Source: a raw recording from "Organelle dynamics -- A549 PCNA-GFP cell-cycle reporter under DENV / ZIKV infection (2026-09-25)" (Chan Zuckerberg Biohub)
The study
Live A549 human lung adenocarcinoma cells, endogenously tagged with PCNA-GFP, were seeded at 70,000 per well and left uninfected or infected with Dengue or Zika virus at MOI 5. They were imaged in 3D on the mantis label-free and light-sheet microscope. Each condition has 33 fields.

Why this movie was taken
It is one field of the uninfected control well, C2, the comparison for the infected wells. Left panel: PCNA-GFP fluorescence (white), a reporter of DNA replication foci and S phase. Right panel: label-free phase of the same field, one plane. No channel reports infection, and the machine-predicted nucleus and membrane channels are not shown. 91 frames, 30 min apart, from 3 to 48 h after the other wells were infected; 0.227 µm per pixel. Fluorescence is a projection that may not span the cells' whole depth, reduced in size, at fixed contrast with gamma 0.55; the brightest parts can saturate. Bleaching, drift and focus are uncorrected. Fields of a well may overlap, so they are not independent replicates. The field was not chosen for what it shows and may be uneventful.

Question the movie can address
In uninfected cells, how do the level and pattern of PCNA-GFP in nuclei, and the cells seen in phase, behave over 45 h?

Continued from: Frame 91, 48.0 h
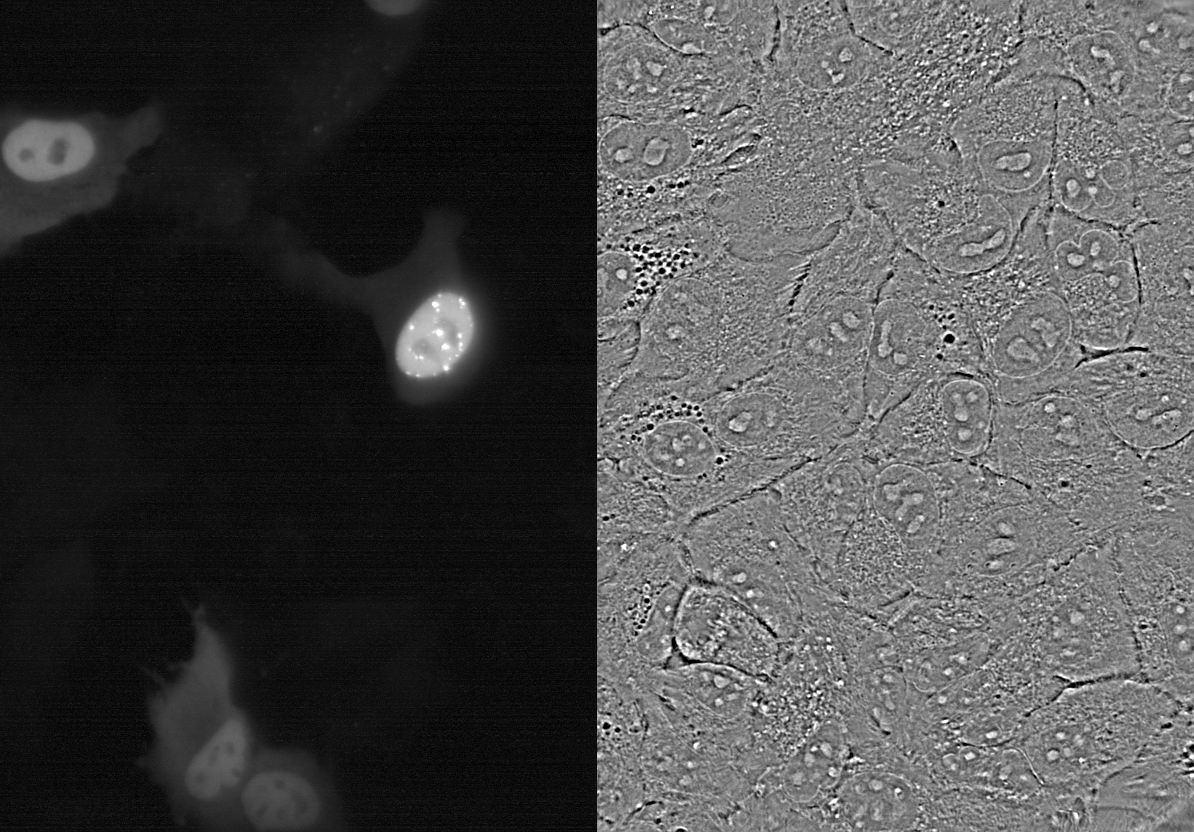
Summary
Uninfected A549 cells cycle asynchronously as they fill the gaps between them. Diffuse PCNA loads onto chromatin as replication foci in S phase, becomes diffuse again in G2, and floods the cell when the nuclear envelope breaks down.

The lower tagged cell, already replicating at 3.0 h, lost its foci by 13.5 h and divided between 17.5 and 18.0 h. One daughter began S phase at 24.5 h, ended it at about 38.5 h and divided at 45.0–45.5 h, a full cycle of about 27.5 h. Its crawling sister waited about 15 h in G1, began S phase at about 33.0 h and retained only late foci at 48.0 h. The edge cell followed the same course, leaving S phase by 17.0 h and dividing at 20.0–20.5 h; its daughter still in view then stayed focus-free for 27.5 h. The large nucleus never showed an S-phase pattern or mitosis while visible, and its PCNA dimmed steadily from about 10 h. GFP-dark neighbours, probably untagged, divided repeatedly, with a burst at 24–29 h.

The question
The movie answers the question clearly for pattern but only partly for level. After an early phase of bright clumps, foci go from fine to rim-associated to coarse and fewer, then vanish within about half an hour to an hour (12.5–13.5, 16.0–17.0 and 38.0–39.0 h). Mitosis disperses PCNA, and daughter nuclei recover it over hours: in three daughters the nucleus-to-cytoplasm ratio rises from about 2 to between 4.5 and 7 during G1. In phase, cells spread, round up, cleave and re-flatten, with no evident widespread death.

Level is uncertain because focus, projection depth, illumination, bleaching and saturation are uncorrected. Still, nuclear PCNA rises through S phase in the crawler, while it falls to less than half in the large nucleus and by about a third in the focus-free edge daughter. Only a few tagged lineages are followed, so the timings illustrate uninfected behaviour without defining a population average.

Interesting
1. The lower cell's daughters differ in G1 (6.5 versus about 15 h) but have similar S phases (about 14 and 15 h). In RPE1 cells, sister G1 lengths are positively correlated, and variation in G1 length depends on p53 rather than p21, which mediates full arrest (PMC5364389). One-sided DNA damage or different local contacts could therefore explain this pair. The timing difference is secure to about half an hour, the cause unknown. Tracking many sister pairs with CDK2, 53BP1 and p53-activity reporters would test it.

2. The edge cell's daughter and the large nucleus stay focus-free for much of the movie while their PCNA falls. Loss of tagged PCNA marks cell-cycle exit in several lines, though not in HeLa (PMC5464964), and p21-dependent quiescence exists in TP53 wild-type lung cancer cells (PMC11876327). Both may be quiescent or arrested; I am confident that foci are absent, less so of the state, since the large nucleus also moves to the field margin. Ki-67, p21, EdU and DNA content could separate long G1, quiescence and G2 arrest, and show whether the large nucleus is polyploid.

3. Both sisters begin S phase with bright clumps spread through the nucleoplasm before finer foci appear. This may reflect clustered early-firing domains that later disperse, with moderate confidence given focus changes and only two cells. Short EdU pulses and 3D imaging every few minutes would test it.

